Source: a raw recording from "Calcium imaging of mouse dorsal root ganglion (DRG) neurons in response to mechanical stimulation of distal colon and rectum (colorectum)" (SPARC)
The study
The authors image whole DRGs, ex vivo and still connected to the distal colon and rectum, to characterise how colorectal sensory neurons respond to mechanical and chemical stimuli, and where in thoracolumbar and lumbosacral ganglia those neurons lie.

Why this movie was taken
It is one of many recordings across ganglia, mice and stimuli, not chosen for what it shows. It films the T13 ganglion of a male mouse, 20.7 weeks, zymosan group. VGLUT2 sensory neurons express GCaMP6f (brighter when calcium rises). The stimulus, read from the file name, is probably graded colorectal distension (15 to 60 mmHg); onset times are not recorded. 'Lyr2' is not explained. Widefield; 175 frames, one kept in 12 of 2100, over about 35 s (timed from this mouse's other recordings), so brief events can be missed. Scale unknown. Top: fluorescence as deposited, reduced in size. Bottom: same field, aligned, rise over baseline relative to surroundings (black none, white 6%), lightly smoothed in space and time; changes shared by the whole field are hidden, and focus shifts, movement or drifting debris can light up. Rings or crescents there during tissue shifts are probably dust on the optics.

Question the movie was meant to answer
Do any neurons in this ganglion change their calcium signal during the recording, and if so which, when and for how long?

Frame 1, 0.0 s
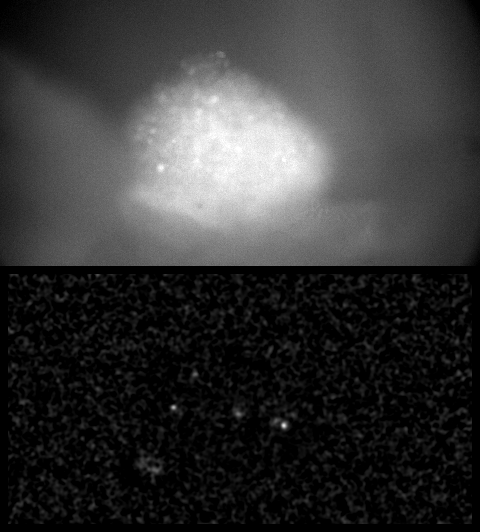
The T13 ganglion is packed with the somata of primary sensory neurons, whose single axon splits into a branch to peripheral tissue and a branch to the spinal cord. A small minority normally supply the distal colon, with thoracolumbar fibres travelling mainly in the splanchnic nerves; most serve skin, muscle or other viscera. Stretch of the gut wall opens mechanosensitive channels in the endings, and the spikes reach the soma, where voltage-gated channels admit calcium and GCaMP6f brightens. Distension, probably 15 to 60 mmHg, would test which somata respond and at what pressure; zymosan is used to sensitise these afferents.

At the start most neurons are quiet: the ganglion glows with resting GCaMP6f and out-of-focus light, and individual somata resolve best along its thinner edge. A few cells already sit above their own baseline, most clearly one soma toward the tapered end, with weaker ones in the middle and on the opposite side. Each matches a bright spot in the raw image, so they are probably neurons with ongoing activity or calcium still falling from earlier firing, though slow bleaching could contribute. The brightest resting soma shows no rise, so its brightness probably reflects expression or steady calcium. The ragged patch at the ganglion's lower margin is not soma-shaped and is probably artefact.

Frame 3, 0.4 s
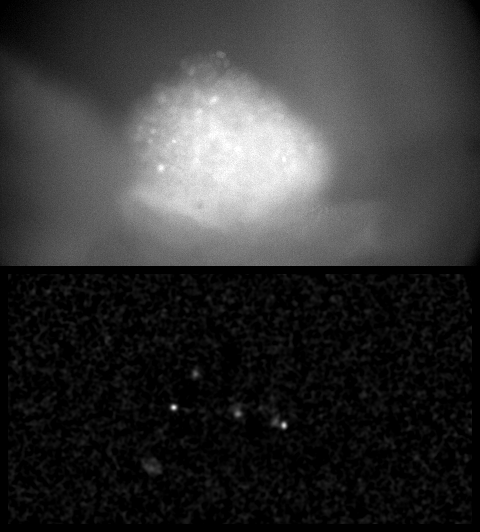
One small neuron on the side of the ganglion away from the tapered end is gaining calcium: its signal climbs at both steps, from weak to about as bright as the tapered-end soma, and the cell stands out more sharply in the raw image. GCaMP6f reports a single burst of spikes within a few tenths of a second, so a climb lasting 0.4 s would fit continued firing that adds calcium faster than pumps clear it. The raw image also looks slightly crisper, so a small focus shift could contribute.

A soma closer to the ganglion's outer edge is faintly raised but does not change over these steps, while the tapered-end and central cells hold roughly steady, which fits ongoing rather than newly evoked activity. With onset unrecorded, none of this can be tied to distension.

The patch at the lower margin has become a smooth oval, so my artefact reading was too firm; it may be a deep, blurred neuron, or moving tissue.

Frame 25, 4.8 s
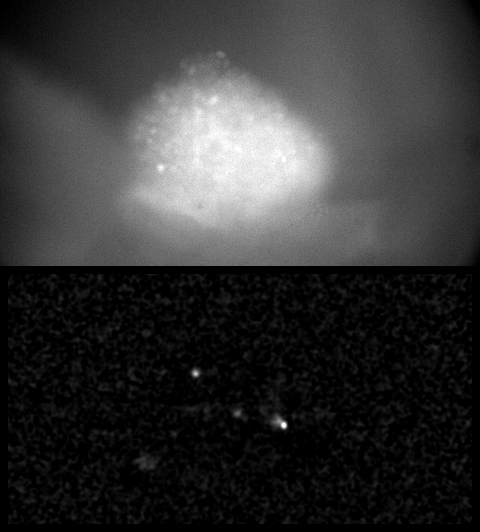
Two neurons now show opposite calcium courses. The small neuron on the side away from the tapered end loses most of its signal by 1.2 to 1.4 s, partly recovers at about 2.0 s and is back in the background by 3.4 s. Its firing was therefore probably a short burst followed by a second, weaker one, after which pumps and exchangers cleared the calcium. Its two peaks make simple defocus an unlikely cause.

The soma above it climbs from about 0.6 s to a peak near 2.4 s, then loses about a quarter of its rise by 4.8 s, suggesting firing that continues at a slowly falling rate, or slower clearance.

The tapered-end soma also strengthens until about 1.2 s and then stays near the ceiling of both displays, so small changes in it are hidden; the dimmer glow beside it may be a neighbour or scattered light. The central cell fades slightly after 3.6 s. Another neuron, between the middle of the ganglion and its upper flank, rises briefly near 4.4 s and is gone by 4.8 s, as a spike or two would look. This staggered activity in a few cells does not look like many neurons recruited together.

The lower-margin patch waxes, wanes and changes shape, so moving or defocusing tissue is more likely than a neuron.

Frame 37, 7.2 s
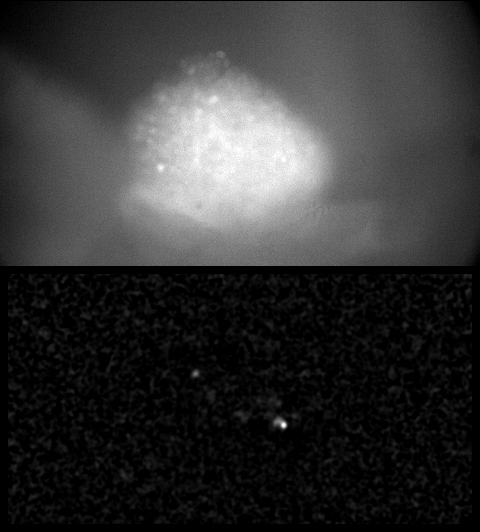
The neuron nearer the ganglion's outer edge is now clearing its calcium: its signal holds fairly steady to about 6.0 s, then falls to a weaker but still distinct spot by 7.2 s. Calcium in this cell has stayed raised for several seconds, whereas somatic GCaMP6f signals after single spikes in such ganglia fade within 1 to 2 s [PMC6513768]. Its firing has therefore probably slowed or stopped, letting pumps and exchangers overtake calcium entry.

The central cell sinks almost into the background by about 6.8 s, continuing its earlier fade. The tapered-end soma stays well above baseline, which fits ongoing firing. The glow beside it persists as a crescent, so a neighbouring cell remains possible, but slight tissue shift could produce the same shape.

The tissue jolts at about 6.1 s and the background around the ganglion then settles at a slightly different level, as it would if the attached colorectum were being filled, so a pressure step may have begun here. No neuron switches on within the next half second and two are falling, so a step of low pressure would not have recruited visible cells. The lower-margin patch vanishes at 6.0 s and returns at 6.4 s, around the jolt, which strengthens the case for tissue movement.

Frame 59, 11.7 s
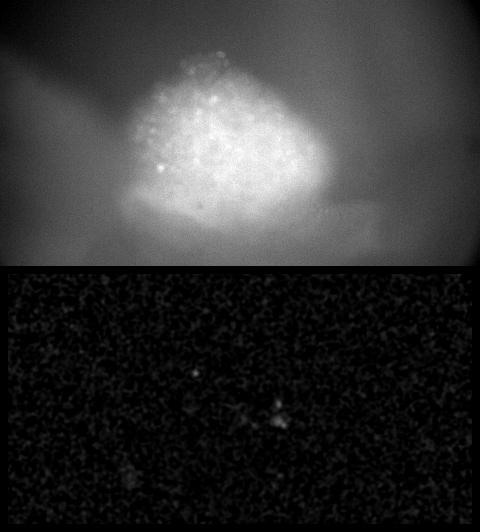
The tapered-end soma, the strongest responder so far, is now clearing its calcium. Its signal starts to slip at about 7.6 s, is half gone by about 10 s and is down to a third by 11.7 s, when the cell is lost in the raw glow. A decline spread over several seconds is slower than recovery from a few spikes, so its firing has probably slowed gradually instead of stopping at once. The glow beside it outlasts the drop, which argues against light scattered from that soma and favours a neighbouring cell or displaced tissue.

A compact spot just beyond this soma rises from about 7.2 s, peaks at 8.4 s and is gone by 10.3 s, with a raw soma at the same place, so another neuron has probably fired a brief burst. A third nearby source rises steeply between 10.3 and 10.9 s and holds, also with a raw soma, so it too is probably a neuron and not shifting tissue.

The neuron nearer the outer edge sinks almost into the background by 8.6 s, then rises again to about 10.9 s, probably with a second, weaker bout. The tissue moves back at about 11 s, so if the jolt at 6.1 s began a pressure step, this would be its end; none of these cells switched on and off with it.

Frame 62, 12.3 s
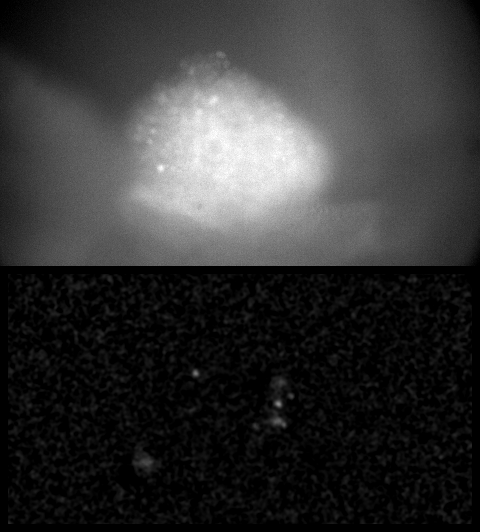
The neuron nearer the ganglion's outer edge is holding its second calcium rise. Its spot stays compact, dips slightly near 12 s and is a little brighter by 12.3 s; the raw image is slightly sharper then, so refocusing could explain so small a gain as well as renewed firing.

Near the tapered end, the small source that was already present at 11.7 s strengthens in place over about 0.6 s, and a small bright soma can be made out at its position in the raw glow. A neuron adding calcium from a few more spikes would look like this. The weaker glow below it, around the remnant of the strong responder, changes little, so that neuron shows no new burst. A cell farther into the ganglion, at background until about 11 s, is faintly rising, too weak to judge alone.

A broader, faint patch appears farther along at 11.9 s and is fuller by 12.1 s. It is too diffuse to call one soma, and the lower-margin patch shifts and brightens over the same steps. Tissue movement therefore probably contributes to both, and their shared timing is weak evidence for distension-evoked recruitment.

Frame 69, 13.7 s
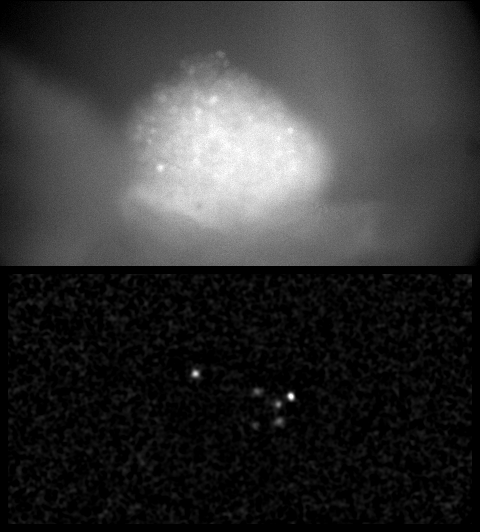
A neuron at the ganglion's edge near the tapered end has just fired strongly. Its signal is barely above background until 12.9 s, is weak at 13.3 s, then climbs steeply to become the brightest source by 13.7 s, matching a sharp new spot in the raw image. Such a fast rise fits a burst of spikes opening voltage-gated calcium channels. Other somata are no sharper than before, so focus does not explain it.

The neuron nearer the outer edge gains calcium again, mainly between 12.9 and 13.3 s, then stays high, so its second bout has probably intensified. A source farther into the ganglion, on its upper flank, appears at about 13.1 s and is still building. The deeper cell peaks weakly near 13.3 s and slips back. The small source between the new responder and the earlier strong one fades after 13.3 s, as if its calcium is being cleared.

The surrounding tissue begins to shift slowly at about 12.7 s, less abruptly than at 6.1 s, so a second pressure step may have started. Three cells rise within about a second of it, the first hint of shared recruitment, but chance overlap in an active ganglion would look the same.

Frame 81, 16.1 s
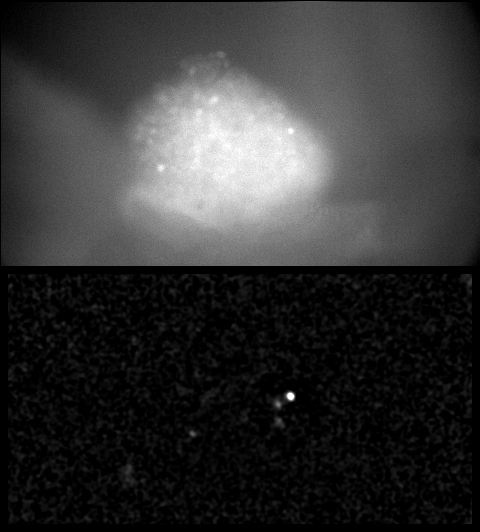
The neuron at the ganglion's edge near the tapered end is sustaining a large calcium load. Its signal stays at the display's ceiling from 14.1 to 16.1 s and its spot broadens, while the raw soma stays distinct. More than two seconds without decline fits continued firing, with calcium entering at least as fast as pumps and exchangers remove it, although saturation hides any peak or early fall.

The source farther into the ganglion, on its upper flank, behaves differently: it peaks near 14.3 s with a clear soma in the raw image, and is nearly gone by 15.3 s, like a neuron that fired one short burst; this is the cell that rose briefly near 4.4 s. The neuron nearer the outer edge dims steadily into the background by 16.1 s, so its second bout has ended.

The small source beside the edge neuron fades, then regains signal from about 15.5 s. Because it dimmed while its neighbour stayed bright, scattered light alone is unlikely. A faint central spot, first detectable at about 15.5 s, is still too new to judge at 16.1 s. Cells that rose together near 13 s have already parted company, so the ganglion still shows a few neurons on separate schedules.

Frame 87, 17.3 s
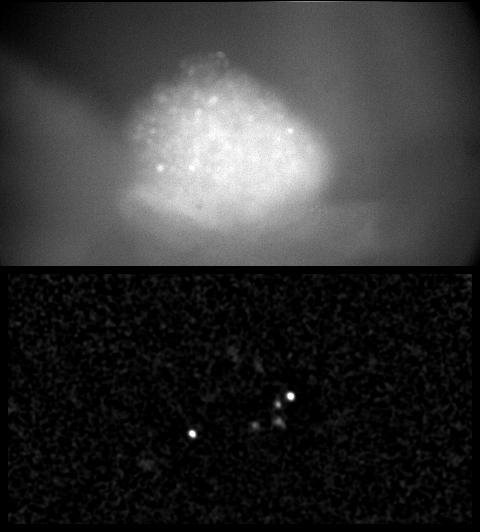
A neuron in the middle of the ganglion is accumulating calcium and becomes the second strong source. The spot too new to judge at 16.1 s climbs at every step and reaches the display's ceiling by about 17.1 s, with a sharp soma now standing out in the raw image. A climb of about a second and a half from its first trace, slower than the edge neuron's jump, suggests a train of spikes whose calcium entry outpaces clearance, though temporal smoothing softens the slope. Other somata do not sharpen appreciably, so focus does not explain it.

The edge neuron stays at the ceiling, so its firing has probably continued for over three seconds; its raw spot looks slightly dimmer, a possible early decline hidden by saturation. The two weaker sources beside it persist. The deeper cell that peaked weakly near 13.3 s emerges again by 16.7 s and holds, which suggests a second, firmer bout in a weakly active neuron.

The two strong rises began a little over two seconds apart. The central one started well into the probable second pressure step, not at its onset, so if distension drives both, their thresholds or latencies differ; independent firing remains equally possible.

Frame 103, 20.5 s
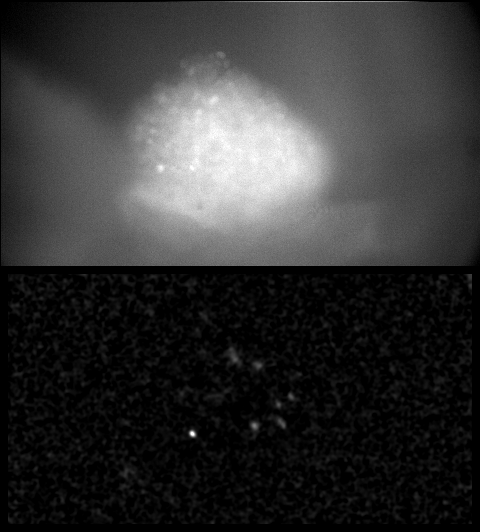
The edge neuron is now clearing its calcium load. Its spot stays at or near the display's ceiling to about 19.5 s, but the raw soma starts to dim at about 18.5 s, and by 20.5 s only a faint remnant is left. Firing has therefore probably slowed or stopped after roughly five seconds, letting pumps and exchangers overtake entry. Its small neighbour peaks near 18.7 s and then fades in parallel.

Two cells that were active earlier fire again. The neuron just beyond the tapered-end soma brightens from about 17.7 to 18.9 s with a raw soma, a brief bout like its one at 8.4 s. The tapered-end soma itself recovers weakly between about 17.5 and 20 s, so it had not fallen silent for good. The central neuron stays near its peak and is only just beginning to dim, while the deeper source holds.

The surrounding tissue moves back at about 17.5 s and shifts again, more strongly, at about 19.2 s, so a second pressure step probably ended and a third began. The edge neuron's decline trails that end by about a second, as a distension response might, yet it keeps falling through the new step. No compact source jumps at 19.2 s.

A compact source toward the ganglion's upper side grows by 20.5 s, possibly a weakly active neuron. The broader patch beside it and the lower-margin patch remain more like moving tissue.

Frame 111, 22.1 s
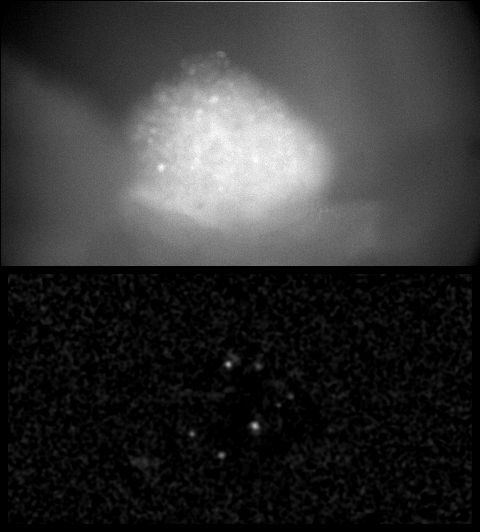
The central neuron is now clearing its calcium. Its spot falls from the display's ceiling at 20.7 s to a weak remnant by 22.1 s, while the sharpness of other somata hardly changes, so lost focus does not explain the drop. Firing has probably slowed or stopped after a calcium rise lasting about six seconds in all, similar to the edge neuron's. The edge neuron shows a small, brief rebound near 21.9 s, probably a few late spikes.

The deeper source gains calcium instead and is now among the brightest, with a distinct soma in the raw image. It is therefore more convincingly a neuron, probably firing at a low rate that has increased. A further small neuron nearer the lower margin emerges at 20.7 s and builds over about a second, which fits a modest spike train.

Within the upper patch, a compact spot climbs from about 21.3 s and is clear by 21.9 s, with a matching gain in the raw image, so that patch contains a neuron and not just moving tissue. These rises begin one and a half to two seconds or more into the probable third pressure step, at different moments, so activity is still passing between cells without common onset.

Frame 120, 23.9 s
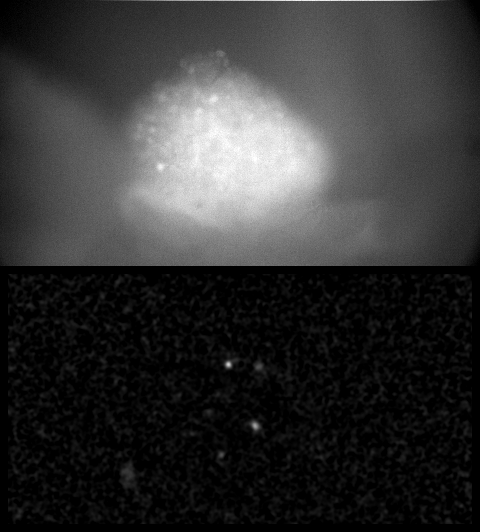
A neuron in the middle of the ganglion, between the central neuron and the upper group, fires a short burst. Its spot appears by 22.5 s, peaks near 22.7 s and is mostly cleared by 23.7 s. Single spikes in such somata raise GCaMP6f by at least about 3% and fade within 1 to 2 s [PMC6513768], so this rise of about 4% in the raw image fits one or a few spikes, unlike the five-second loads of the two strong responders. The whole ganglion dims by about 2% between 22 and 23.5 s, probably from focus or something crossing the light, but a local gain against that dimming is unlikely to be its product.

The small neuron near the lower margin peaks around 21.9 and again near 22.7 s, then fades, so its modest train has probably eased. The deeper neuron holds its calcium almost level, which suggests steady low-rate firing.

The compact upper source dips by 22.7 to 23.1 s, then climbs above the deeper one by 23.9 s while the glow beside it fades. It has probably fired a second bout, though the dimming may deepen the dip.

The surrounding tissue moves back at about 23.8 s, probably the end of the third pressure step; the upper neuron is still rising then. The lower-margin patch vanishes and returns displaced, as moving tissue would. Recruitment remains sparse and staggered.

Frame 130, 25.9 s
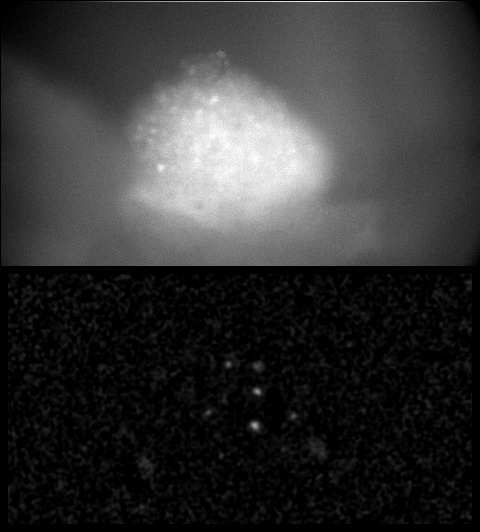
A neuron between the deeper source and the upper group has just gained calcium sharply: nothing stands out there at 25.3 s, but a compact spot rivals most other sources by 25.9 s. Its position is that of the upper-flank cell that fired briefly near 14.3 s, and well away from the one that fired near 22.7 s, so this is a further burst in a cell that had fully recovered. Such a fast rise fits closely spaced spikes.

The surrounding tissue shifts again at about 25.4 s, probably a fourth pressure step, and this neuron rises within about half a second of it. The source just beyond the old tapered-end soma, which fired at 8.4 and 18.2 s, also brightens between 25.3 and 25.9 s. Two cells at one onset is the closest coincidence since 13 s, but both have also been active at other times.

The compact upper neuron loses calcium gradually over the two seconds, so its second bout has probably slowed. The small neuron near the lower margin recovers near 24.5 s, then weakens. A faint source toward the central neuron builds to about 25 s and holds, probably a weakly active neuron. The deeper neuron stays high throughout, so a general loss of focus does not explain the declines. The diffuse patches near both lower flanks change shape, as moving tissue would.

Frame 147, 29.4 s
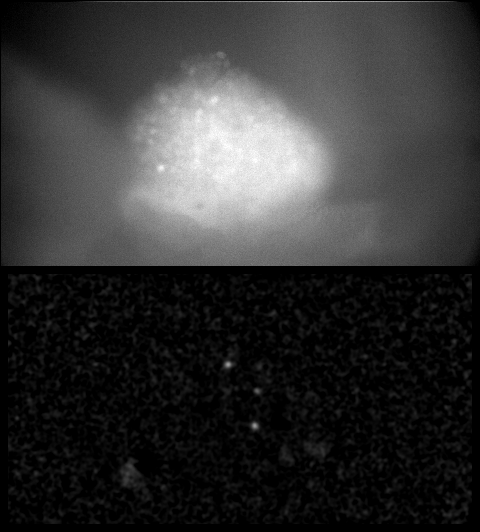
The neuron between the deeper source and the upper group turns its burst into a sustained bout. Its calcium peaks near 26.8 s, settles to about two thirds of that through 28.8 s, then falls to a weak spot by 29.4 s. Some three seconds raised, against about two for its event near 14.3 s, points to continued firing, strongest at first, with clearance now overtaking entry. The bout starts just after the probable fourth pressure step and begins to fade before the surrounding tissue moves back, so an adapting response to distension is possible but not shown.

In the upper group, the compact neuron farther from the tapered end loses much of its signal by 27.2 s, recovers by 27.8 s and is among the brightest by 29.4 s, so it has probably resumed firing. Its rise as the middle neuron falls argues against a general focus change. The deeper neuron stays raised but sags slightly, perhaps as its firing slows.

The source toward the tapered end is nearly gone by 26.6 s; a rise and fall of about a second, at a place that has fired before, fits another short burst in the same neuron. The lower-margin patch returns displaced as that border shifts in the raw image, strengthening the case for tissue movement.

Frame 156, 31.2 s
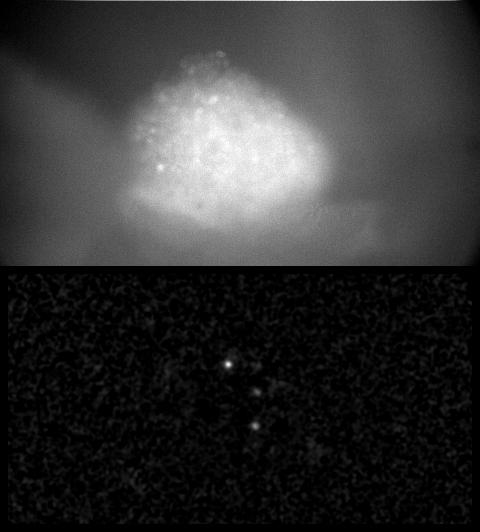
The compact upper neuron farther from the tapered end is still accumulating calcium. Its spot brightens gradually to about 30.8 s and stays high at 31.2 s, making it the strongest source in the ganglion. A rise of about three seconds since it recovered fits continued firing in which calcium entry slightly outpaces clearance, a slower build-up than the edge neuron's abrupt jump. The faint glow beside it could be scattered light or a neighbour.

The middle neuron does not simply finish clearing: it is low at 29.6 s, partly recovers by 30.0 to 30.2 s and weakens again by 30.8 s, probably a few later spikes. The neuron toward the tapered end also flickers up weakly around 30 to 30.4 s. The deeper neuron stays raised with only a slight sag, so its low-rate firing has probably continued.

The surrounding tissue moves back at about 30.5 s, probably the end of the fourth pressure step. The upper neuron keeps its calcium through that release, so its firing does not depend on the step. No other neuron clearly joins, leaving activity sparse and without a common onset. The lower-margin patch nearly vanishes at 30.6 s, as the tissue moves, returns at 31.0 s and fades again, as moving tissue would.

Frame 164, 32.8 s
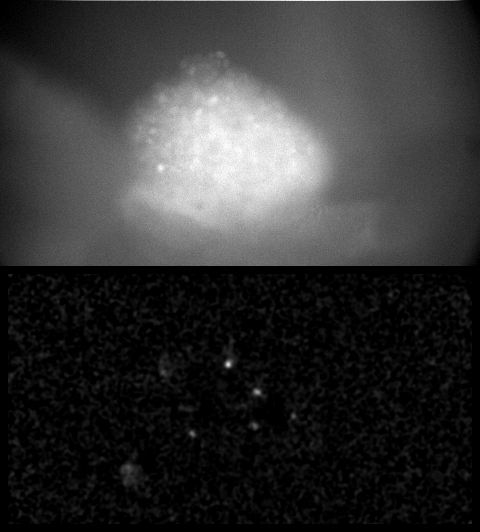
The middle neuron is gaining calcium again: its spot is weakest around 31.6 to 31.8 s, then climbs to 32.8 s, becoming the second strongest source. The deeper neuron fades over the same second, so a general focus change does not explain both. The middle cell has therefore probably fired another bout before fully clearing the last, making the later spikes suggested at 31.2 s more likely, while the deeper cell's low-rate firing has probably slowed.

The compact upper neuron stays high without a clear further rise, as if calcium entry and clearance now roughly balance.

Two known cells become active again. The neuron just beyond the old tapered-end soma rises by 31.8 to 32.0 s and persists for about a second, another weak bout in a cell that has fired several times. The central neuron, which cleared by about 22 s, begins to rise at about 32.4 s and is distinct by 32.8 s. The probable pressure steps are over and the surrounding tissue is still, so neither rise follows a step seen here.

The lower-margin patch returns and a second diffuse patch forms nearer the outer edge, more like moving tissue than recruitment. Compact activity remains sparse and staggered.

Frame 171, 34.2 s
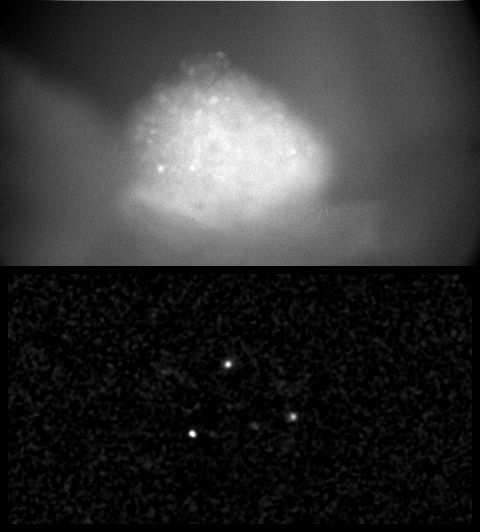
The central neuron has fired strongly again. Its signal climbs within about half a second to the display's ceiling and stays there through 34.2 s, while the sharp soma seen at 17 to 20 s reappears at the same place in the raw image. This onset is faster than its first, which took about a second and a half, and fits a high-frequency burst with firing that probably continues, although saturation hides any early decline. The surrounding tissue does not shift, so no new pressure step is evident.

The weaker source toward the tapered end also gains calcium, mainly between 33.2 and 33.8 s, then holds. A raw soma stands out there, confirming it as a probable neuron, and this is the largest of its bouts.

The middle neuron clears its latest bout by about 33.8 s, and the deeper cell weakens to about half its best level, while the compact upper neuron stays high. These opposite courses argue against a general focus change. Two rises within a second could share an input, but other cells falling quiet makes broad recruitment unlikely. The diffuse patches fade, as moving tissue would.

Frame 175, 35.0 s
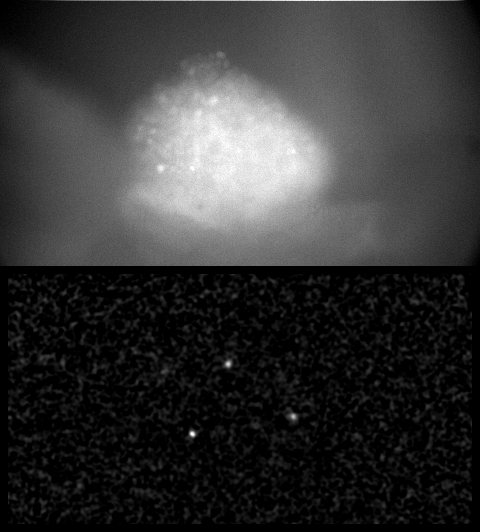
The central neuron is probably starting to clear the calcium of its second strong bout. Its signal holds at the display's ceiling to about 34.6 s, then its spot shrinks slightly by 35.0 s and its raw soma dims. Firing has probably slowed after about two seconds, but the recording ends before recovery can be followed. The compact upper neuron and the tapered-end neuron dim a little but stay well above baseline, so calcium is still raised in both. The deeper cell's weakened signal is nearly lost in a background that is grainier in the last frame. A faint, broad glow toward the outer edge persists from 34.4 s without becoming a clear soma, so I would not count it as a response.

Across the recording, about fifteen neurons showed calcium rises lasting from about one second to many seconds, several of them repeatedly. Four shifts of the surrounding tissue, each lasting about five seconds, probably mark the pressure steps. No neuron rose in all four or only during them, so the staggered timing fits ongoing or independently triggered firing better than one synchronous response; a distension-evoked component in individual cells cannot be excluded.

